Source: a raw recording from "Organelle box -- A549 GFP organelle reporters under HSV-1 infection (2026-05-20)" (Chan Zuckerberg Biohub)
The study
Live human lung adenocarcinoma A549 cells, each well carrying one of eight GFP-tagged organelle markers, are left uninfected or given mCherry-tagged herpes simplex virus 1 (HSV-1) at MOI 3 and imaged on a spinning-disk confocal.

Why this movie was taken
It is one of 16 fields from infected well B2 with the GOLGA2 marker; 9 fields of uninfected well A2 are the control. The collection records organelles over the course of infection; this field was not chosen for what it shows. Top left: GFP-GOLGA2 (Golgi apparatus), a maximum projection that may not span the cells' whole depth. Top right: label-free phase reconstructed from brightfield, one plane. Bottom left: viral mCherry, a signal that fills infected cells, one plane. Bottom right: Hoechst (DNA), one plane. There are 8 frames, at 0, 3, 6, 9, 12, 15, 18 and 21 h after virus addition; 0.349 µm per pixel. Fluorescence is reduced in size and shown at gamma 0.7 with fixed contrast; the brightest parts can saturate. Bleaching, drift and focus are uncorrected. Cells can move, divide or detach unseen between frames, and fields of one well may overlap.

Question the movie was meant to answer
Do the Golgi marker, cell shape, nuclei and viral mCherry signal change over 21 h after virus is added, and if so when and in which cells?

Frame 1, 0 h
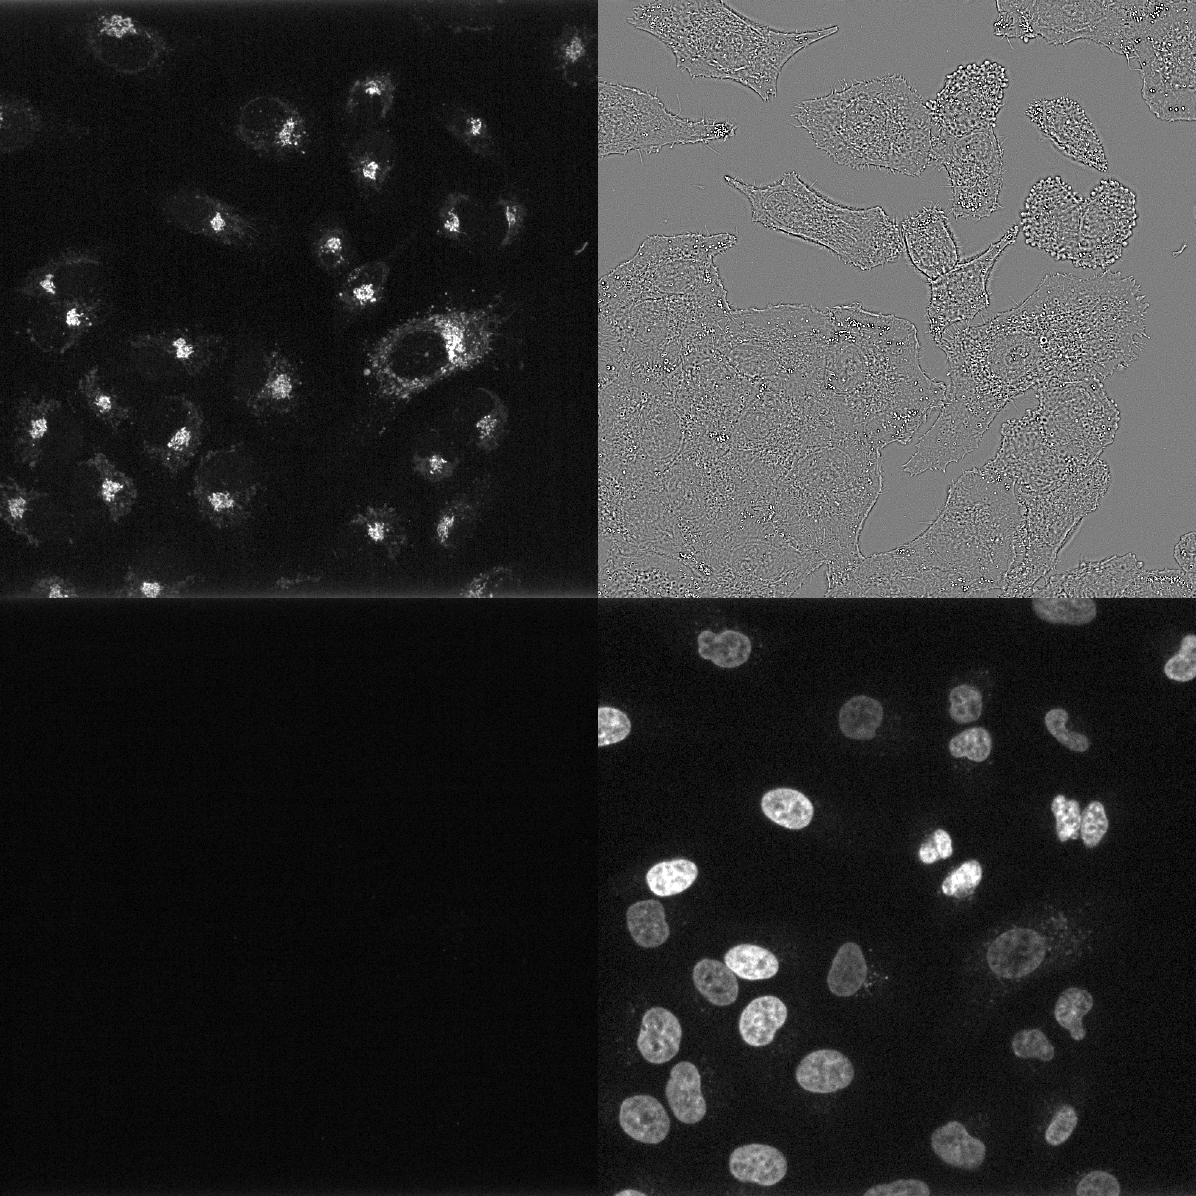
These A549 cells are lung epithelial tumour cells whose secretory pathway is marked by GFP-GOLGA2 (GM130), a cis-Golgi matrix protein that helps tether incoming vesicles and maintain stack organisation. In interphase, dynein normally gathers Golgi stacks along microtubules near the centrosome, forming one ribbon beside the nucleus. HSV-1 will challenge this arrangement: from other work, its capsids travel to the nucleus, viral genes switch on in sequence, new capsids exit and acquire their final envelope from trans-Golgi or endosomal membranes, and the Golgi often fragments.

At 0 h the cells look essentially pre-infection. No cell shows viral mCherry above background, so reporter expression has not become detectable; this cannot tell us whether particles have already bound or entered. Most cells hold GOLGA2 in a compact, granular juxtanuclear cluster. One large, spread cell carries brighter marker extending around its nucleus, perhaps from higher expression, so a dispersed Golgi alone will not prove infection. Most cells are flat and adherent, many joined in a cohesive island, while a closely apposed, rounded pair may be recent daughters. Their nuclei keep textured chromatin with darker, probably nucleolar, regions, but some are already lobed and Hoechst intensity varies, making each cell its own best baseline.

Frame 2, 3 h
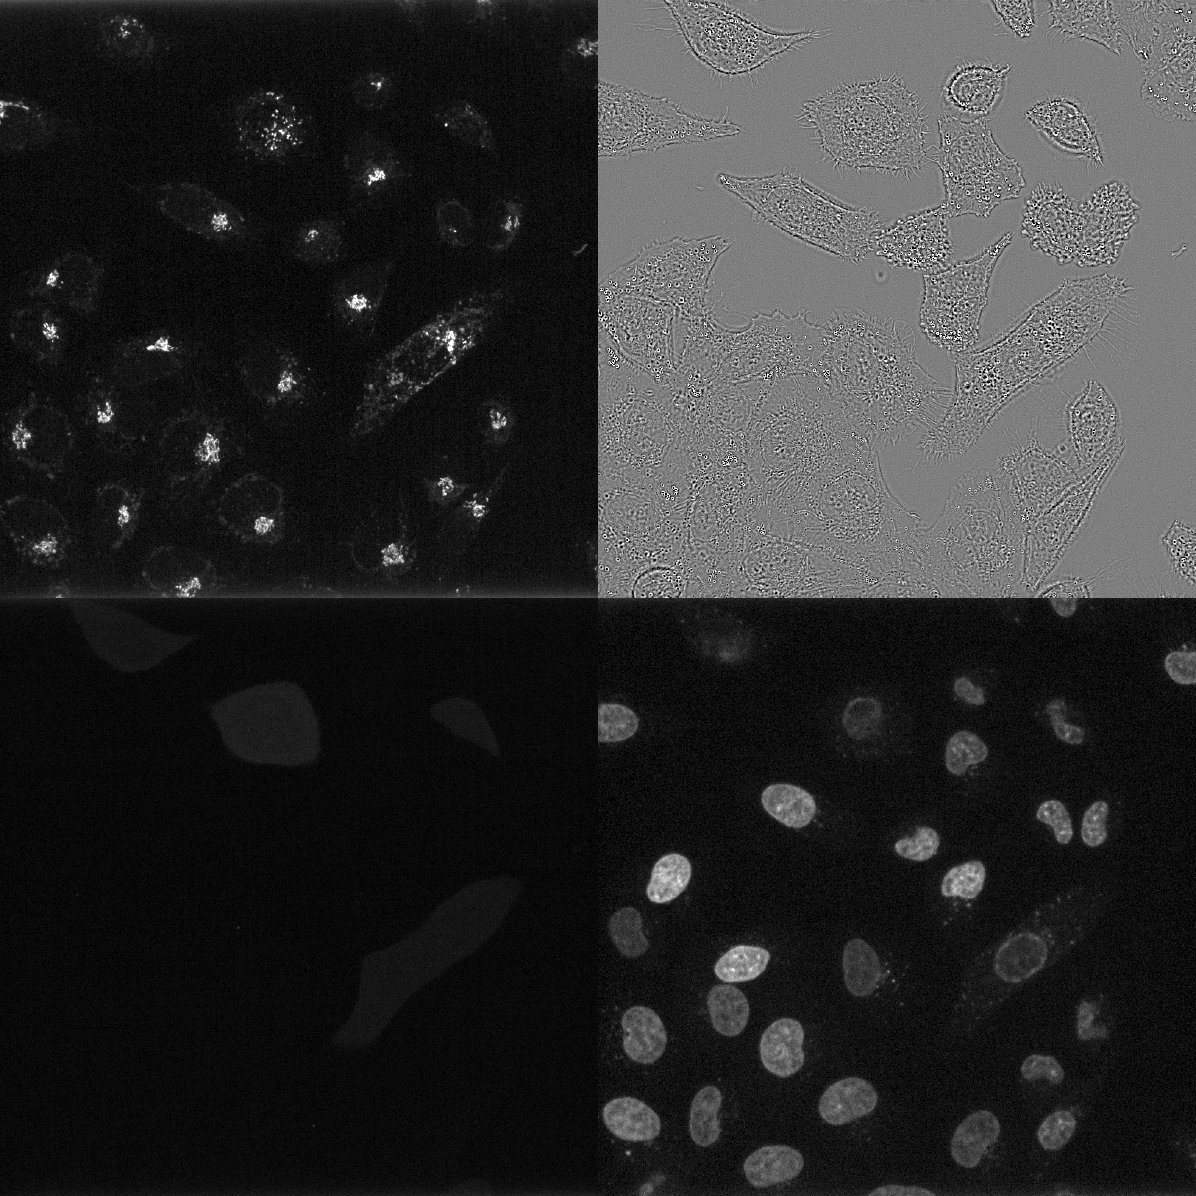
Viral gene expression has become detectable in a minority of cells: four now carry faint mCherry throughout the cell, a fifth shows where the field cuts it off, and the rest remain at background. The four are isolated or at colony edges; perhaps their exposed membranes took up more virus, though so few cells cannot establish that.

In the broad isolated cell, the compact GOLGA2 cluster has broken into scattered puncta, and the large bright cell has narrowed, leaving thin retraction fibres, with its marker spread along its length. Its Golgi was already extended at 0 h, so only the further spread counts as change. The other two positive cells also lose their bright clusters, although one of their nuclei is out of focus. In the broad and large cells, Hoechst now forms a thin rim around a dimmer interior, whereas most mCherry-negative nuclei stay filled and textured despite general dimming. In other work, HSV-1 replication compartments push host chromatin outward (PMC5378911), so nuclear takeover probably is beginning here.

Most negative cells keep juxtanuclear Golgi, but one of the rounded pair has lost its bright cluster without detectable mCherry: undetected infection, focus or normal remodelling could explain it. Another negative cell, beside the broad one, has rounded up, so shape can change before the reporter is detectable.

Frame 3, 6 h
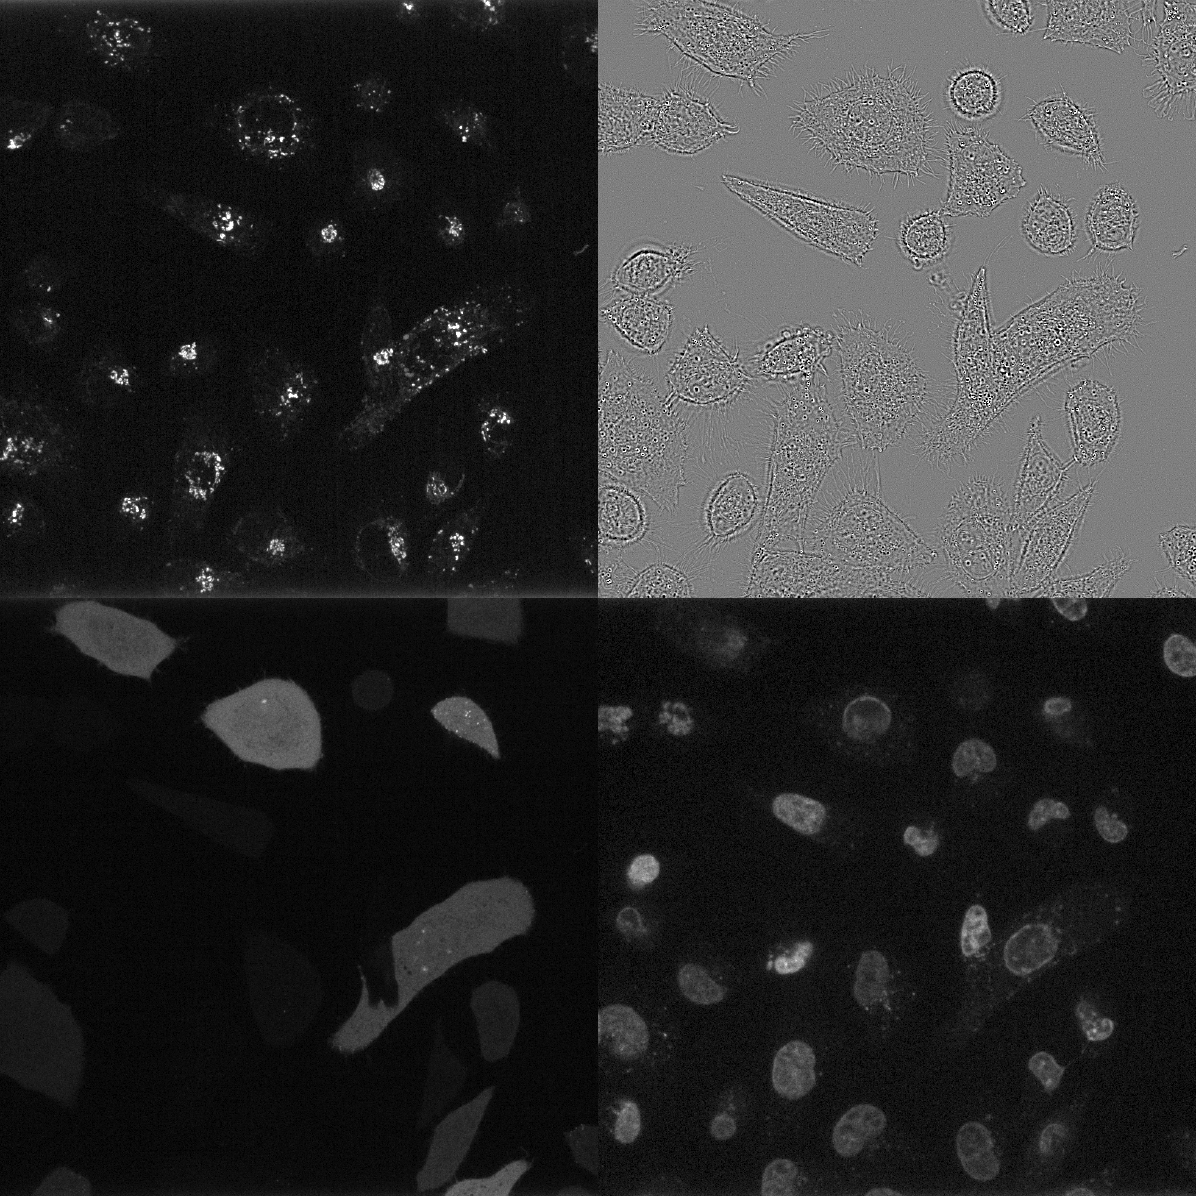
Infection is advancing asynchronously: mCherry rises sharply in the early cells, so viral expression is building up there, while roughly a dozen more cells become faintly to moderately positive. These late starters probably differ in entry timing, viral dose or permissiveness; in other work, onset varied by more than 3 h between cells even at MOI 5 (PMC5671993).

In the broad early cell, GOLGA2 puncta now ring the nucleus, and the large cell's extended marker has resolved into separate spots; both keep rim-like Hoechst. A mCherry-negative cell crossing the large one retains a compact Golgi and filled nucleus, so contact with an infected cell does not by itself disrupt them. A negative cell lower in the island has nevertheless opened its GOLGA2 into an arc of puncta, so Golgi loosening is not confined to reporter-positive cells.

The island has pulled apart, its cells contracting on retraction fibres. Some mCherry-negative cells also rounded, with small, bright or clumped nuclei, so undetected infection or general stress could contribute. Two neighbouring cells, barely positive, have clumped, lobed nuclei: division or nuclear damage is possible.

The apposed pair has separated; the missing cluster has returned while its partner's has dimmed, favouring focus or normal remodelling over infection.

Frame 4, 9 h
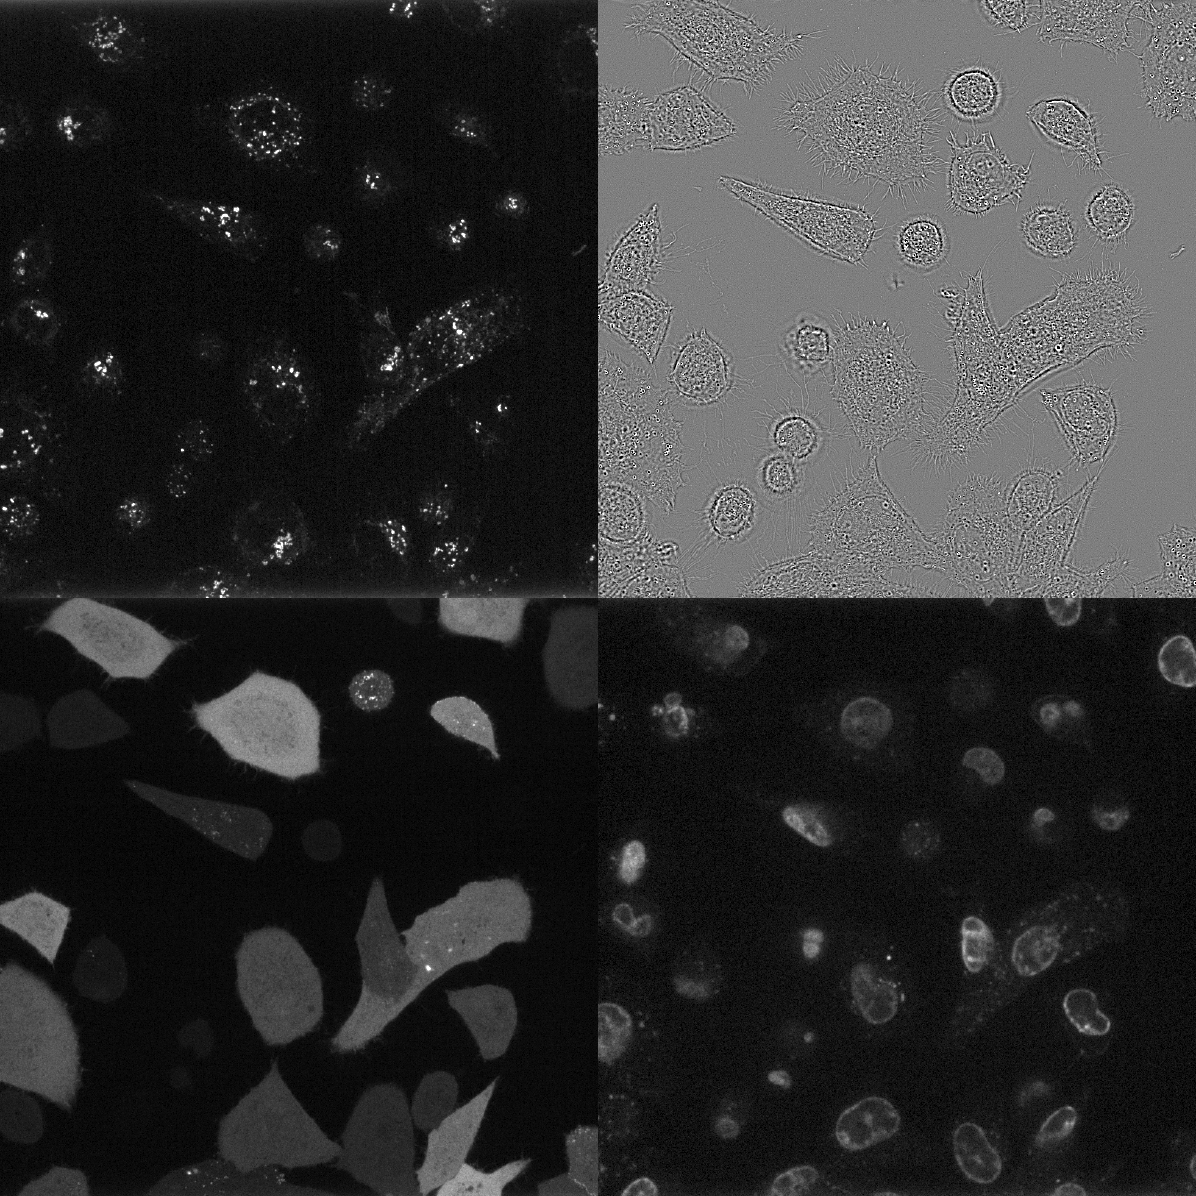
Infection is now detectable in most of the field: about three-quarters of cells show mCherry, roughly double the share at 6 h, while several contracted cells remain at background. Most late starters brighten four-fold or more; the early cells, including the large one, are still building up too, but only 1.6- to 1.9-fold, so the late starters are catching up. Without a second-round marker, delayed first-round expression remains as likely as new spread.

Golgi break-up accelerates in this interval, with the share of bright GOLGA2 held in large clusters falling from about three-quarters to under half across the field. The cell crossing the large one tests the link to infection: as it turns mCherry-positive, its compact cluster loosens and its Hoechst shifts to the rim. Several other newly bright cells also gain rimmed nuclei, probably as replication compartments displace chromatin, yet some keep clustered Golgi, so chromatin change need not await full Golgi dispersal.

One lower cell has given way to two touching, rounded cells with small nuclei and scattered GOLGA2, probably by division. A contracted neighbour, with condensed Hoechst and little GOLGA2 or mCherry, may be dying. Of the two clumped nuclei, one is now multilobed in a spread cell whose Golgi has regathered, perhaps after faulty mitosis.

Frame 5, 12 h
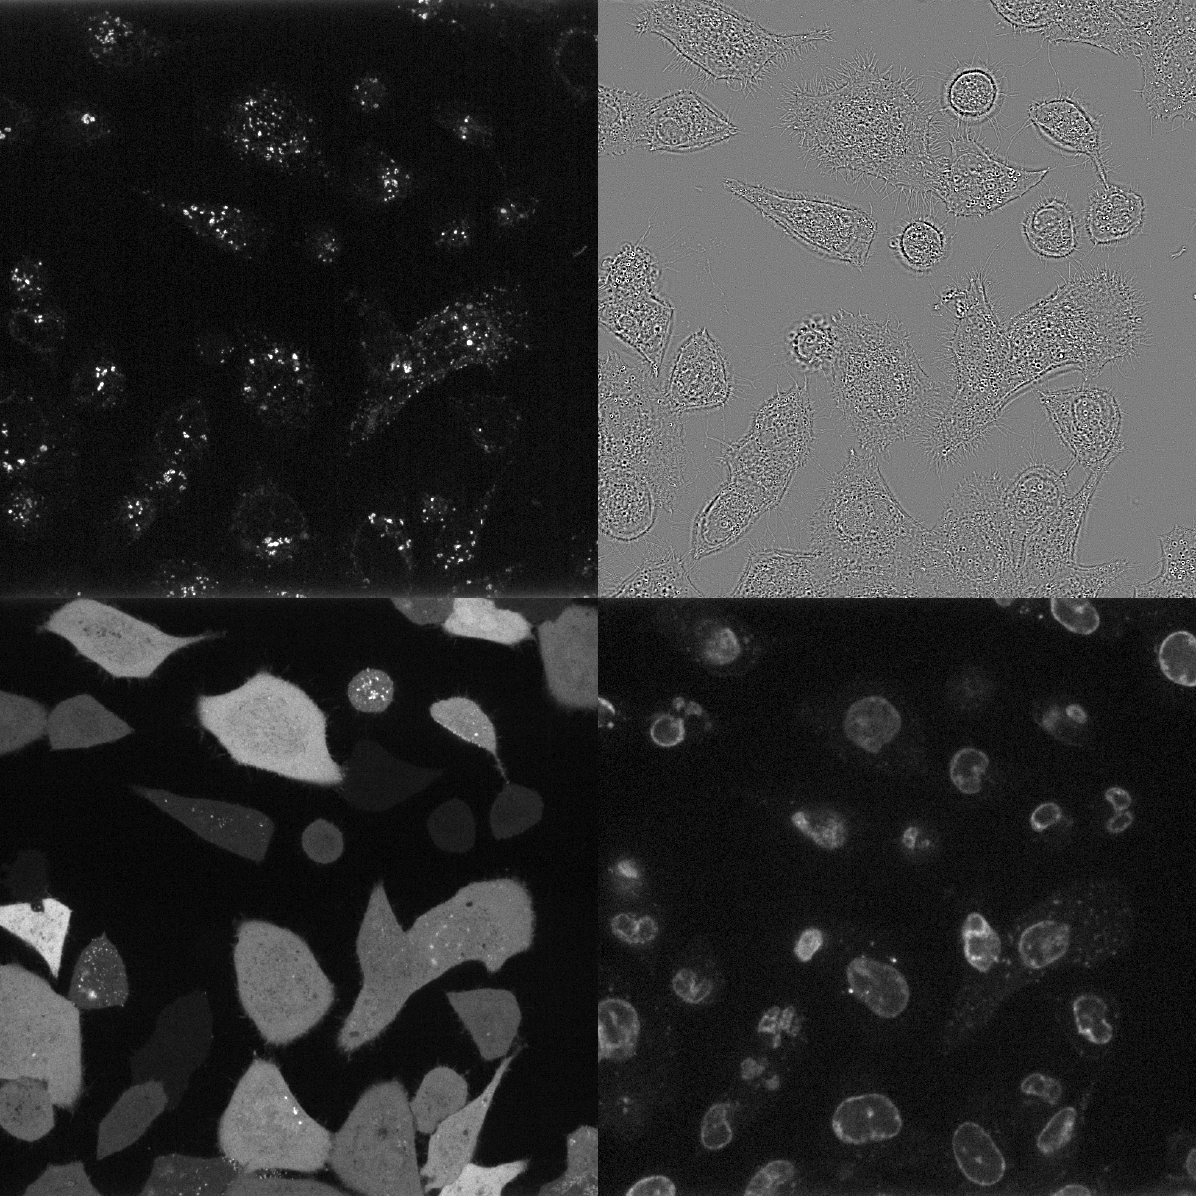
Late starters keep catching up: nearly all the cells still at background at 9 h are now faintly mCherry-positive, leaving the condensed, contracted cell as the clear exception. Several cells that turned on later at least double their signal, while the early, bright cells gain only about a tenth to a half, perhaps because reporter expression is starting to level off. The crossing cell now nearly matches the large one. A faint step of about 15% remains at the old boundary, so their cytoplasms have probably not mixed and the convergence needs no fusion.

GOLGA2 disperses further in the central oval cell, whose cluster becomes puncta around its nucleus, yet a bright cell below keeps a compact strip. Viral expression and Golgi scattering are therefore only loosely coupled.

Some contracted cells respread as their nuclei enlarge and gain rims despite barely detectable mCherry. Rims may precede strong reporter signal, but could also reflect recovery or division, weakening them as a specific infection sign. The touching pair has flattened with clustered, multilobed nuclei, favouring faulty mitosis. The contracted neighbour looks blebbed and its nucleus stays condensed, which could mean death or a strongly retracted living cell.

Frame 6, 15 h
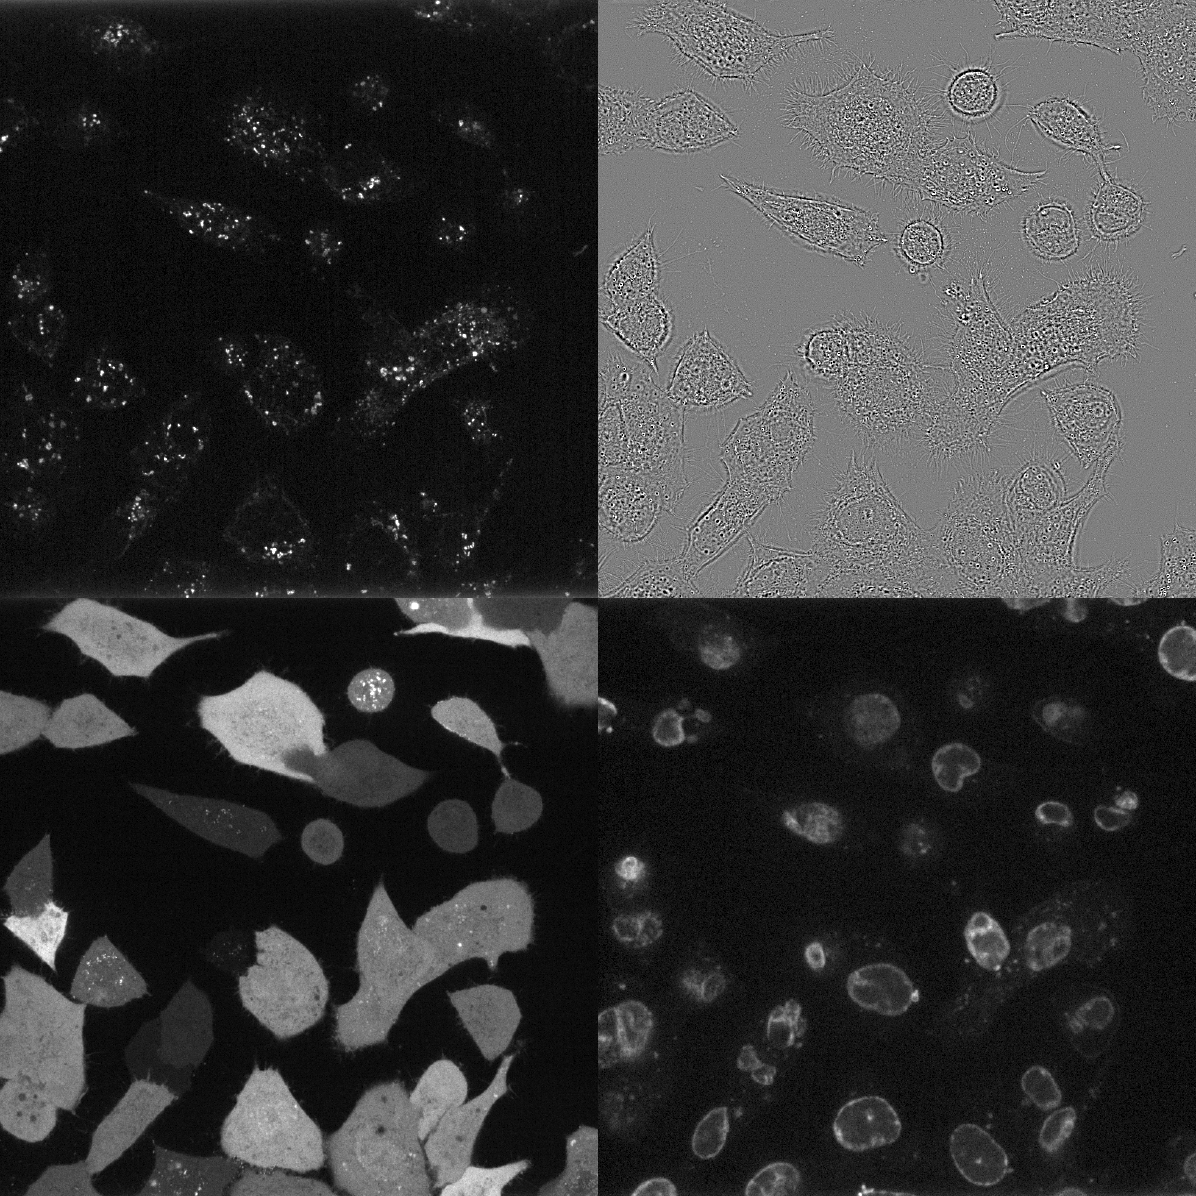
Late starters are still building up viral protein while the early, bright cells hold roughly steady, consistent with reporter expression nearing a plateau. The faint cell beside the bright upper cell gains mCherry clearly, as do several other dim cells. It overlaps that neighbour with a sharp brightness step, so their cytoplasm has not mixed. The crossing cell has overtaken the large one and is now about 20% brighter across the same boundary. Because the step has reversed rather than disappeared, two overlapping but separate cells are much more likely than a fused pair.

Golgi disruption reaches more cells: the small triangular cell at the left loses its tight GOLGA2 cluster to scattered puncta, whereas the bright lower cell still keeps its strip. Several indented or lobed nuclei become larger and smoother with Hoechst rims, probably as expanding replication compartments press chromatin outward, although single-plane focus contributes.

The contracted neighbour is probably alive: it has smoothed, regained GOLGA2 puncta, become faintly mCherry-positive and pushed against the oval cell, whose edge is now notched. Its nucleus remains small, so full recovery is uncertain.

